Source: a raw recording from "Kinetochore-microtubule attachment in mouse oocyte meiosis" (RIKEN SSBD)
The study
The authors ask how the stability of kinetochore-microtubule attachments is regulated in space and time during meiosis I in mouse oocytes, including the roles of Aurora B/C kinases and of phosphatase at kinetochores.

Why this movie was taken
It is one of a set of recordings following Aurora B/C activity at chromatin with an H2B-tagged FRET sensor. The archive says 500 nM AZD1152, an Aurora kinase inhibitor, was added 1.5 h after nuclear envelope breakdown, but the frame of addition is not recorded and this oocyte may be an untreated control. Left: confocal fluorescence, maximum projection of 5 planes 5 µm apart; green is the donor channel, magenta the acceptor channel, scaled separately, so hue is not a calibrated ratio. Right: transmitted light, middle plane. 47 frames, about 5.03 min apart, 0 to 231.3 min; the meiotic stage at time 0 is not recorded. 0.119 µm per pixel, 30 µm field. Images are smoothed, gamma 0.8, with fixed contrast; bleaching is uncorrected. Whole-field jumps are probably microscope re-centring.

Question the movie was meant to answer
Does the sensor's signal on the chromosomes change over time in this oocyte, and how do the chromosomes' arrangement and position change meanwhile?

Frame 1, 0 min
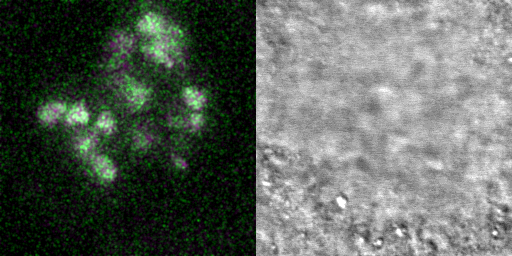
The system is a mouse oocyte in meiosis I, in which 20 bivalents (paired homologous chromosomes) must be captured by a spindle built without centriole-containing centrosomes. From other work, Aurora B/C phosphorylates kinetochore proteins and loosens their grip on microtubules, allowing wrong attachments to be corrected, while phosphatases such as PP2A-B56 oppose it and let attachments stabilise as meiosis proceeds. Here the histone H2B tag carries the sensor onto chromatin, so it marks the chromosomes and also reports the local kinase-phosphatase balance. In the widely used Aurora B sensor design, phosphorylation lowers FRET, raising donor relative to acceptor emission; I assume this one behaves likewise. It averages over chromatin rather than reading kinetochores alone.

At this moment the chromosomes are condensed but not aligned: separate clumps, some probably holding several bivalents, are scattered over roughly 20 µm with no metaphase plate. They lie in a granule-poor zone bordered by granular cytoplasm, with no clear nuclear envelope, which fits early prometaphase, probably soon after envelope breakdown. Donor and acceptor both label the clumps, giving a starting point but not an activity level. Patchy differences between clumps are within the noise, and the dimmer ones may simply lie between the widely spaced focal planes.

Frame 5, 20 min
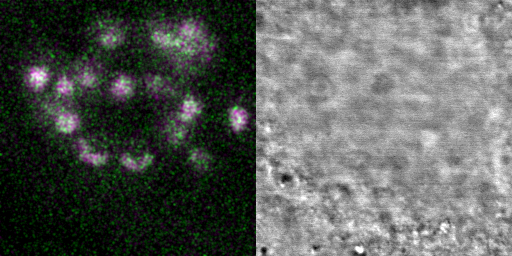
The bivalents have separated from one another and moved outward, so many now line a ring, about 14 by 9 µm, around a centre with little chromatin. The ring appears progressively: a row of bivalents first arches over the emptying middle, then clumps on the opposite side resolve into short, bent bodies. In other mouse oocytes, bivalents travel along the surface of the young, still rounded spindle to the rim of its future equator, forming a "prometaphase belt" before they are stretched and aligned (PMC12457643). That probably happens here, though no microtubules are labelled and the ring is a projection. A large cluster and an isolated bivalent remain outside it, so congression is incomplete.

Acceptor signal gains on donor in every group of chromosomes: the ratio rises by about half, mostly after 10 min, as donor emission falls by about a fifth while acceptor emission rises. Bleaching cannot raise acceptor emission, so FRET itself has probably increased. In the chromatin-bound Aurora B sensor used in other cells, FRET falls on phosphorylation (PMC4798973); if this one is alike, the rise means net dephosphorylation: lower Aurora B/C activity, greater phosphatase activity, or both. The inhibitor could cause this, but its timing is unknown.

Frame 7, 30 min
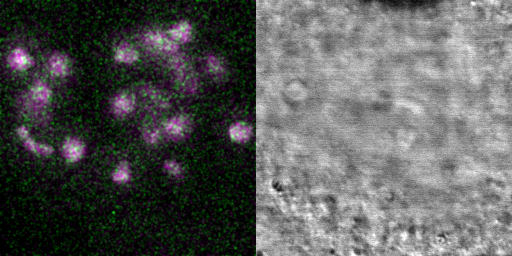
The bivalents are still being moved individually rather than gathering into a plate. The large cluster outside the ring has loosened into several bodies, strung out toward the ring's far side. The bivalents on the opposite side move farther outward, leaving a wide chromatin-poor gap. One bivalent from the arch now sits near the former empty centre, so the ring has become an uneven, two-sided scatter. Neighbours travel in different directions, by about 2–3 µm, which field drift cannot explain. Probably they are being pushed and pulled by a growing or turning spindle while their kinetochore attachments remain provisional, but neither spindle nor kinetochores are visible. Loss of the ring makes my belt reading less secure: it may have been a passing arrangement or a projection effect.

Acceptor signal keeps gaining on donor at nearly the same pace, by about a quarter in these 10 min. All groups of chromosomes share in it, the loosening cluster no more than others, so the cause acts across the whole chromatin rather than where chromosomes are being rearranged. Acceptor emission rises again while donor falls, so continuing net dephosphorylation explains this better than unequal bleaching.

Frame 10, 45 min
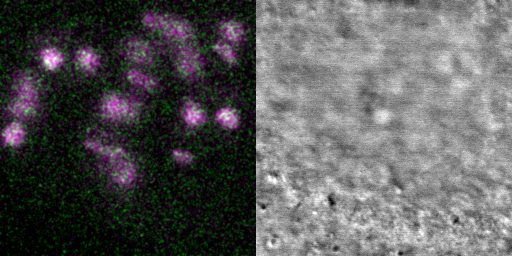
The bivalents are still being moved one by one and forming new small groupings, without congressing to a plate. One bivalent leaves the cluster above the former centre and travels about 5 µm outward to an outlying neighbour, mostly after 35 min. On the near side of the wide gap, another crosses about 4–5 µm and by 40 min overlaps a second one, forming an elongated body. Two others close their separation from about 7 to 4 µm. These routes differ too much to be drift, so microtubule forces probably act on each bivalent separately, through unstable kinetochore attachments or pushes on the arms. Overlap in projection does not prove contact.

The chromosomes still span roughly 27 µm, which fits an unfinished or abnormal spindle; the unlabelled spindle cannot distinguish them.

Acceptor signal gains on donor by about a further sixth, more slowly than before, in isolated and grouped bivalents alike. The ratio is now about twice its starting value. Acceptor emission has kept rising as donor falls, which favours a chromatin-wide fall in net phosphorylation over donor bleaching. If phosphorylation is falling, it has not yet brought alignment.

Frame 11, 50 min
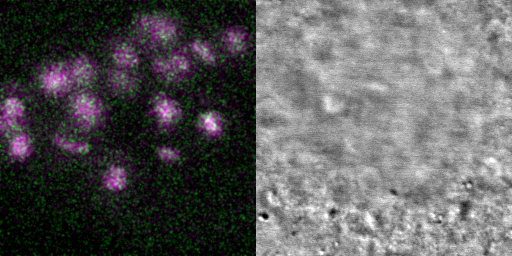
The bivalents are still exchanging neighbours rather than settling on an equator. The elongated body formed by 40 min resolves into two, a thin, bent bivalent and a compact one, whose centres move from about 4 to 6 µm apart. That pairing was therefore transient, or only an overlap in projection. Meanwhile the large chromatin body near the middle travels almost 4 µm toward the two bivalents at the edge of the wide gap, which themselves draw together. These three close into a loose group and the gap narrows.

Whole-field drift may account for some common movement, but not these changes in spacing. Probably microtubules are pulling or pushing bivalents individually, with few attachments yet stable under balanced tension. The thin and compact profiles could be one bivalent shape seen from different angles, so I cannot infer stretch. Chromosomes still reach across the field, with no plate.

The acceptor-donor balance shows no clear chromatin-wide change; the variation between bivalents could come from depth and noise. This interval gives no firm sign of a further fall in phosphorylation.

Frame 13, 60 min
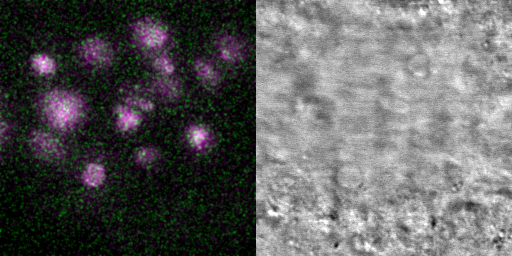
The bivalents are still being moved separately, bringing some together and others apart. Two large chromatin bodies, about 5 µm apart, run into one elongated body by 55 min and appear as one broad, rounded cluster by 60 min. They may have gathered, or one may now lie above the other. Meanwhile a bivalent near the centre moves away from its outlying neighbour, widening their spacing from about 5 to 8–9 µm, mostly before 55 min. The outlying neighbour keeps nearly the same distance from another peripheral bivalent, so drift alone cannot explain this. Probably local microtubule pulls or pushes still dominate, without stable, balanced biorientation.

The thin, bent body gives way to a broad, faint one, as expected if that bivalent turned and moved in depth. The pair at the edge has largely left view with a shared shift, so its loss is not biological. No plate has formed, and no consistent acceptor-donor change indicates altered net phosphorylation.

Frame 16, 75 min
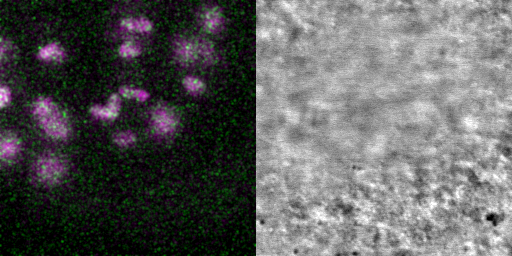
The chromatin groups are breaking up again, so the bivalents still do not hold fixed neighbours. The broad cluster is already uneven by 65 min. By 70 min it shows a compact, bright body beside two dimmer ones arranged in a V. By 75 min the bright body has probably moved away, widening its distance from the pair from about 4 to 6 µm, while the pair keeps together. The earlier merging was therefore temporary proximity or overlap in projection, not lasting aggregation. The large chromatin body beyond the central bivalents also resolves into several separate ones.

A shared shift of about 3 µm after 70 min is probably drift, but it cannot explain these separations. Microtubules probably still push arms or pull on provisional kinetochore attachments. In other mouse oocytes, alignment takes hours after envelope breakdown, so the missing plate need not indicate failure. Acceptor-donor balance shows no consistent chromatin-wide change, so this reshuffling proceeds without a detectable shift in net phosphorylation.

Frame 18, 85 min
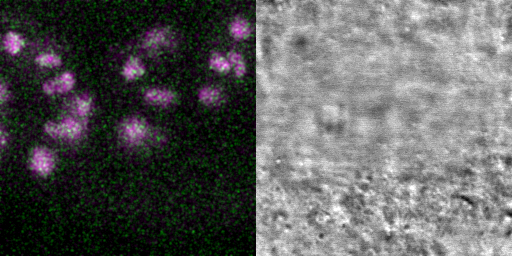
The bivalents are still trading neighbours, and a gap is reopening through the middle of the set. Two bent bivalents near the centre, neighbours at 75 min, come apart by 80 min: their spacing grows from about 4 to about 8 µm, far more than the uneven drift around them. One probably joins the elongated chromatin on one side, which by 85 min has opened into several bodies strung in a loose, curved file. The other, now a short rod, lies with the group across the gap, so that pairing was also temporary. The two dim bodies left from the broad cluster, by contrast, probably stay together within the file.

Probably the bivalents are being sorted around a spindle region by microtubule pushes on arms and still-provisional kinetochore pulls. The file could equally be a projection of a curved chromosome belt; it is too broken to call a plate. Two blurred bodies at the far side sharpen, consistent with movement in depth.

Acceptor-donor balance shows no consistent change, so the rearrangement needs no detectable chromatin-wide phosphorylation shift.

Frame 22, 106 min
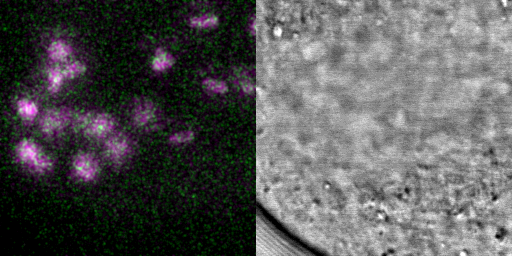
The bivalents are still being redistributed one by one, but some groupings now last. At one end of the curved file, three draw together by 91 min and remain a trio through 106 min. Across the gap, a bivalent leaves its neighbours between 91 and 96 min and closes on an outlying one, from about 9 to 4 µm; they stay paired. Lower down, chromatin occupies the gap by 96 min, forming a loose arc by 106 min, though changes in focus make identities uncertain there. Persistent neighbours could mean steadier attachments, or simply shared microtubule forces. There is still no plate.

The oocyte's surface enters view at 101 min and advances further by 106 min. During that second step cytoplasmic granules and most bivalents shift the same way by about 3–5 µm, so much of the advance is shared movement of the oocyte in the field. Movement of the chromosomes toward the cortex is not shown.

Acceptor-donor balance shows no consistent change, so net chromatin phosphorylation appears steady.

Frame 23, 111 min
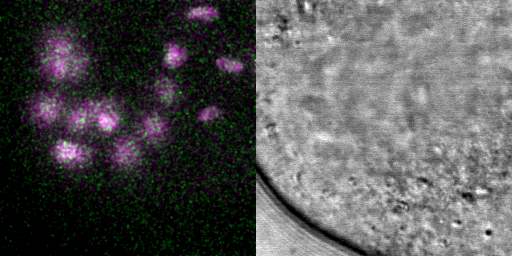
The bivalents are still being repositioned relative to one another, with no plate forming. The single bivalent beside the upper part of the gap and the faint one below it draw together from about 6–7 to 4 µm. The set now forms a broken horseshoe around a chromatin-poor area, possibly bivalents around part of the spindle region, although projection could create this shape. The trio probably persists but blurs into one broad cluster, while a bivalent in the arc becomes compact and bright. These opposite changes suggest that bivalents are moving or tilting in depth, more than a uniform focus shift would explain.

The oocyte surface, cytoplasm and many bivalents shift together by about 3–4 µm, and the nearest chromosomes stay about 7 µm from the surface. There is still no general approach to the cortex, although the trio lags the shared movement and ends up about 2–3 µm nearer.

Acceptor-donor balance gives no consistent sign of changed phosphorylation.

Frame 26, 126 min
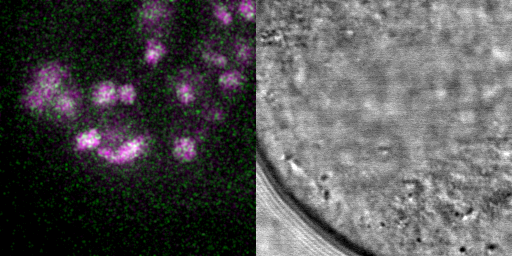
The bivalents now seem to move partly as one set, drifting round in a common direction while still changing neighbours. Between 111 and 121 min those nearest the oocyte surface probably travel along it by about 4–6 µm, while those on the opposite side shift the other way by about 2–3 µm. The surface itself hardly moves until after 121 min, so simple drift does not explain this. A turning spindle could carry them this way, but it is unlabelled and some identities are uncertain.

Within that movement, two central bivalents close from about 6 to 3 µm and stay together. After 121 min, several others gather into a curved row facing the surface, widening the chromatin-poor gap behind it. The trio sharpens, then blurs again, so it probably persists while moving in depth. The row could be bivalents along a spindle edge, but it is not a plate.

Acceptor-donor balance shows no consistent change: this more collective motion needs no detectable shift in net phosphorylation.

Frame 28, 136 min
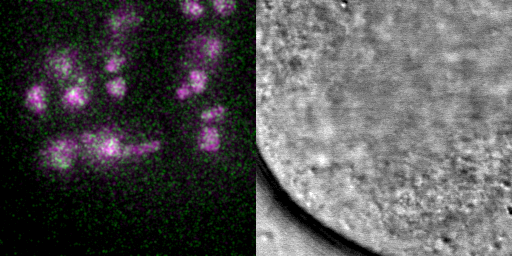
The bivalents are breaking up groupings that had seemed to last, so they still behave as separately moved bodies rather than an aligned set. The central pair separates, widening from about 3 to about 5 µm. By 131 min one member probably overlaps part of the trio, which has resolved into separate bodies about 4–5 µm apart. After 131 min the other gains a new partner, closing on a neighbouring bivalent from about 6 to 3 µm. The earlier impression that this pair had stabilised was therefore premature.

The curved row facing the surface also opens up. One end bivalent draws close to another across the gap, forming a loose file with others on that side. The crescent blurs, then a thin process extends beside a compact body, as if bivalents were turning or moving in depth.

The surface shifts inward and largely returns, which cannot explain these spacing changes. Probably local microtubule forces still outweigh stable, balanced biorientation. Two facing groups could flank a spindle region, but there is no plate. Acceptor-donor balance shows no consistent change.

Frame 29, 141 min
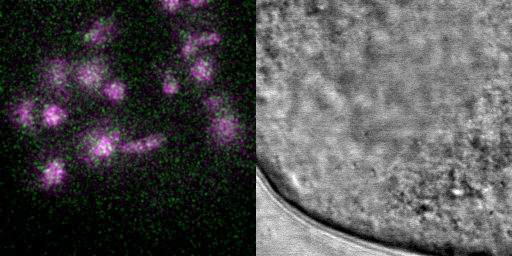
The bivalents again move partly as one set, circulating around the chromatin-poor gap instead of congressing to a plate. Those on one side of the gap shift by about 3 µm, while those in the file across it go the other way by about 1–2 µm. The oocyte surface also moves and changes focus, so drift contributes, but it cannot carry bivalents in opposite directions. A slowly turning spindle could, though spacing changes show that the set is not turning rigidly.

One small bivalent separates from its partner, from about 2 to 4 µm, and enters the gap, while the newest pair stays together at about 3 µm and swings round. The crescent resolves into two compact bodies and a straight rod about 5–6 µm long. The rod may be a bivalent pulled lengthwise by its kinetochores, or one that has merely turned side-on.

Acceptor-donor balance shows no consistent change.

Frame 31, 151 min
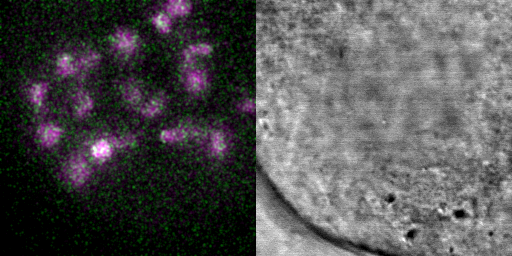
The bivalents are still changing partners, and chromatin now crosses the gap that separated the two facing groups. The small bivalent that had entered the gap continues across it, closing on a body on the other side from about 6–7 to 5 and then 3 µm, while its former partner falls behind. Near the oocyte surface, the rod leaves the bright compact body and probably moves toward the bivalent across the gap, from about 10 to 4 µm. It fades along much of its length by 151 min, so tilting in depth is plausible and sustained stretch is unproven. Another bivalent closes on the bright body from about 6–7 to 4 µm.

These opposing movements exceed surface drift; microtubules probably still move bivalents individually. Most now form a broken outer loop with a few inside, possibly a projected chromosome belt, but not a plate. The bright body is strong in both channels, so it is no clear sign of local activity; acceptor-donor balance shows no consistent change.

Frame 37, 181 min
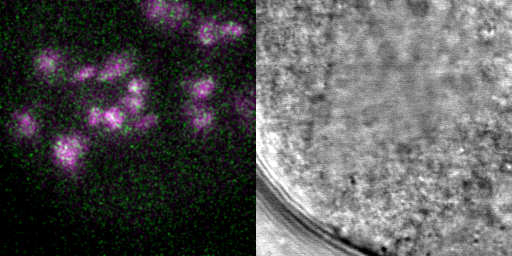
The bivalents are still assembling and losing groupings, now ending as a central cluster with others spread around it. Those nearest the oocyte surface join by 166 min into a curved row about 10 µm long, which could be read as the start of alignment. It breaks by 171 min, opening a gap of about 4–5 µm, so it was no stable plate. The rod shortens to one compact body at that time, which fits tilting better than sustained stretch, while its outlying neighbour blurs, probably leaving the imaged depth.

After 176 min, about five bodies lie within 6 µm of one another. Those on either side move 1–3 µm in opposite directions, leaving a pair across a gap of 6–8 µm. Drift cannot do this. It is not evidence of anaphase, since no plate preceded it; microtubule forces on unaligned bivalents, or a turning spindle seen in projection, are likelier.

Acceptor-donor balance shows no consistent change.

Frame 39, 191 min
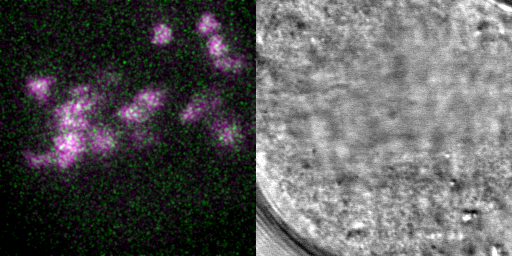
The bivalents again fail to hold a central gathering: the cluster formed by 181 min disperses within 10 minutes, with no plate forming. By 186 min its compact bodies have blurred and spread. By 191 min only an elongated body about 4 µm long and a faint neighbour remain near the middle, while a broad chromatin body moves about 4 µm toward the group nearest the oocyte surface. There it helps make a dense column 8–9 µm long, although projection may stack bivalents that lie at different depths.

On the far side, the large body resolves into two, which part from about 4 to 5–6 µm; one joins two others in a short chain. These divergent routes suggest that microtubule forces still act on bivalents separately, and the lack of two sets moving apart argues further against anaphase. The surface recedes by about 3 µm from the nearest chromatin, giving no support for cortical approach, though focus or drift may contribute.

Acceptor-donor balance shows no consistent change.

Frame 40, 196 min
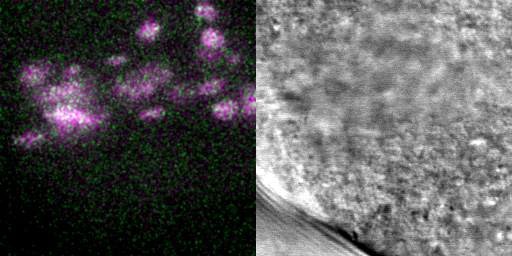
The bivalents are regrouping locally rather than aligning. The dense column near the oocyte surface loses its form: its upper part flattens and dims, while the bright body lower down and its side neighbour probably merge into one bright bar about 6–7 µm long. The bar could be several bivalents stacked in projection, and similar rows have broken within minutes, so it is not evidence of a plate. Chromatin remains spread across the field.

Surface and most chromosomes shift together by about 2–3 µm, probably through drift. The upper isolated bivalent lags, however, and its distance from the elongated central body falls from about 8–9 to 6 µm. That body blurs while two faint neighbours sharpen into small, compact bodies. These opposite changes suggest tilting or movement in depth, as a turning spindle or separate microtubule pushes could cause, rather than a uniform focus shift.

Acceptor-donor balance shows no consistent change; the bar is brighter in both channels, as expected of overlapping chromatin.

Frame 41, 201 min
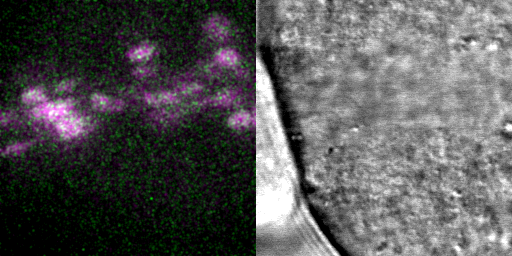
The bivalents are now being spread along a common axis toward and away from the oocyte surface, instead of only trading neighbours, and the cortex is changing shape. The dense bar near the surface tilts and moves about 2 µm outward along this axis while bodies across the field go about 2 µm the other way, widening the distance between the two groups from about 18 to 21 µm. Between them, the elongated body draws out into a faint streak about 7 µm long. Shared drift cannot produce this divergence. The oocyte surface steepens and stands off from the zona pellucida, leaving a clear space between them, and the outermost chromatin projects 2–4 µm beyond it. That chromatin may lie at another depth, or in a protrusion of the surface outside the transmitted plane.

Spindle elongation or an early anaphase without alignment could explain this. In other mouse oocytes, anaphase onset drives the spindle into the cortex, which protrudes as the polar body begins to form (PMC6168559). My earlier case against anaphase is therefore weaker, but one interval cannot exclude a turning spindle and oocyte rotation. Acceptor-donor balance shows no clear change.

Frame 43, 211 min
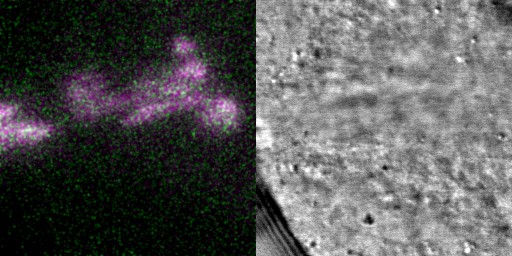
The bivalents, or chromosomes now separating from them, are being drawn into a more ordered array along the axis running inward from the oocyte surface. By 206 min the outer group has packed into a wedge tapering inward. By 211 min the inner chromatin forms near-parallel streaks, 8–10 µm long, converging on compact bodies at the far side, and the upper isolated body has probably joined a broad, blurred mass between the two groups. A granule-poor, faintly streaked band follows the same axis; spindles exclude granules, so it probably marks an elongated spindle.

Disordered anaphase, with chromatin stretched or lagging between poles, now seems more plausible, though tilt or motion could blur bivalents into streaks. Much of the 3–5 µm shift after 206 min is shared drift, and clean separation is not visible. At 206 min the surface still stands off from the zona and the outer wedge lies across it in projection; it then largely leaves view, so whether the cortex goes on reshaping or a polar body forms cannot be followed. Acceptor-donor balance shows no consistent change.

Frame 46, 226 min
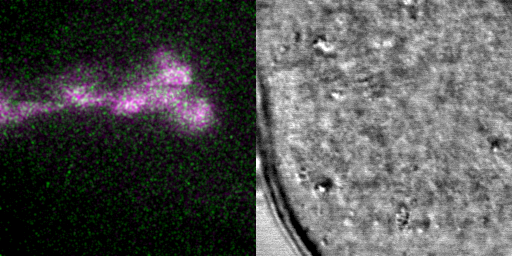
The chromosomes are being strung into one continuous chain along the spindle axis rather than parting into two clean sets. Between 211 and 216 min they mainly shift together by about 2–3 µm, while the blurred middle mass condenses. By 221 min thin chromatin strands extend from both sides of it, and by 226 min a strand bridges toward the outer group, now largely out of view. The inner streaks meanwhile draw up, from about 11 to 8 µm, into brighter bodies and a forked end.

This probably reflects disordered anaphase: some chromatin gathers poleward while lagging or still-linked chromosomes are stretched between. Failed error correction could cause this, but the condition is unknown, and overlapping bodies could mimic a bridge. The middle mass ends about 2 µm nearer the inner end, so these parts are not separating.

The granule-poor band disappears by 226 min as focus changes, so spindle disassembly cannot be inferred. No polar body is visible, and acceptor-donor balance shows no consistent change.

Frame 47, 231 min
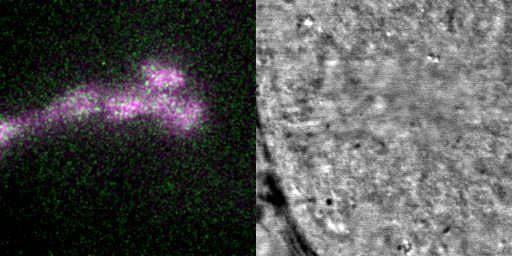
The chromosomes remain joined in a continuous chain along the probable spindle axis, still without two clean sets. The strand between the outer chromatin and the middle mass persists and looks broader, so it is not a one-frame overlap, though stacked bodies could still mimic a bridge. The middle mass and inner end draw closer, from about 14 to 12 µm, while the outer chromatin shifts sideways by 2–3 µm and bends the chain into an arch. The upper fork separates slightly from the chain. A bending spindle with lagging or linked chromosomes probably explains this better than progressive anaphase separation.

Faint streaks reappear in the cytoplasm near the surface, roughly along the chain, suggesting that the spindle remains. The chain's outer end meets the surface in projection. A dark, irregular structure appears nearby; a cortical fold, early protrusion or perivitelline material now in focus could cause it, so polar-body extrusion is not established.

Acceptor-donor balance shows no step in this interval, but since about 190 min it has drifted down to roughly a tenth below its long plateau. Slight rephosphorylation, acceptor bleaching or the crowding of chromatin could each do this; it is small beside the early doubling.

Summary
In mouse oocyte meiosis I, a spindle built without centrioles must capture and align 20 bivalents. From other work, Aurora B/C kinases loosen wrong kinetochore attachments and phosphatases let attachments stabilise; the H2B-linked sensor follows their net balance across chromatin. Here, condensed bivalents begin as unaligned clumps (0 min), then separate into a transient ring by 20 min, perhaps a prometaphase belt. Meanwhile the sensor's acceptor-donor ratio doubles by 45 min. From 30 to about 196 min the bivalents move individually, with groupings forming and breaking (for example 60–75 and 166–171 min). At 111–126 and 136–141 min they also partly circulate around a chromatin-poor gap. Microtubule pushes and unstable attachments probably drive this, but no microtubules are labelled. No stable metaphase plate appears. From 201 min chromatin is drawn out along one axis, while the surface stands off from the zona and the outer chromatin projects beyond it. By 226–231 min it forms a continuous chain with apparent bridges. Disordered anaphase is plausible; projected overlap or a bending spindle is possible. Polar-body extrusion is not established.

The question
Yes, the sensor signal changes. The acceptor-donor ratio about doubles between 0 and 45 min, most steeply from 10 to 35 min and in all groups of chromosomes. Acceptor emission rises while donor falls, which bleaching alone cannot do, and three other oocytes of the set, whose stage and treatment are not stated, show no such rise. If phosphorylation lowers FRET, as in the published chromatin sensor (PMC4798973), this is a chromatin-wide net dephosphorylation. Aurora inhibition would cause it, but the time of addition and this oocyte's treatment are not recorded. The ratio then holds steady to about 190 min and ends roughly a tenth lower; two of the other oocytes also drift down late. The rearrangement is also clear: clumps (0 min), scattered bivalents (30–196 min), then a chain near the surface (231 min), without a plate. Net relocation to the cortex is uncertain because drift and focus changed.

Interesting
1. Chromatin elongates into a chain without prior alignment (201–231 min). This could mean anaphase entry despite uncorrected attachments, with lagging or linked chromosomes. In another oocyte of the set, unaligned chromatin is similarly drawn out between about 200 and 210 min as a polar-body-like protrusion appears; in a third, a ring of chromosomes divides into two sets at about 180–190 min. In other work, oocytes lacking Aurora B/C function misalign chromosomes, and begin polar bodies that they then retract (PMC3937256). Confidence is moderate to high for the chain, moderate for anaphase. Test with tubulin and kinetochore labels, and securin or cyclin B1 reporters to time anaphase onset.

2. Bivalents on opposite sides of the gap shift in opposite directions (111–126, 136–141 min). A turning spindle could carry them while individual forces change their spacing. Confidence is low to moderate, since identities are uncertain. Test by tracking kinetochores and spindle poles in closely spaced 3D stacks.

3. The sensor shift is complete by about 45–50 min, before hours of continued reshuffling. If it is inhibition, losing Aurora B/C activity may leave attachments that cannot be corrected; if it is natural, lower phosphorylation across chromatin is not sufficient for alignment. Kinetochore phosphorylation may also differ from the chromatin average. Confidence is high that the ratio changed, moderate for dephosphorylation and low for its cause. Test with kinetochore-targeted and non-phosphorylatable sensors and timed inhibitor addition, then assay cold-stable attachments.

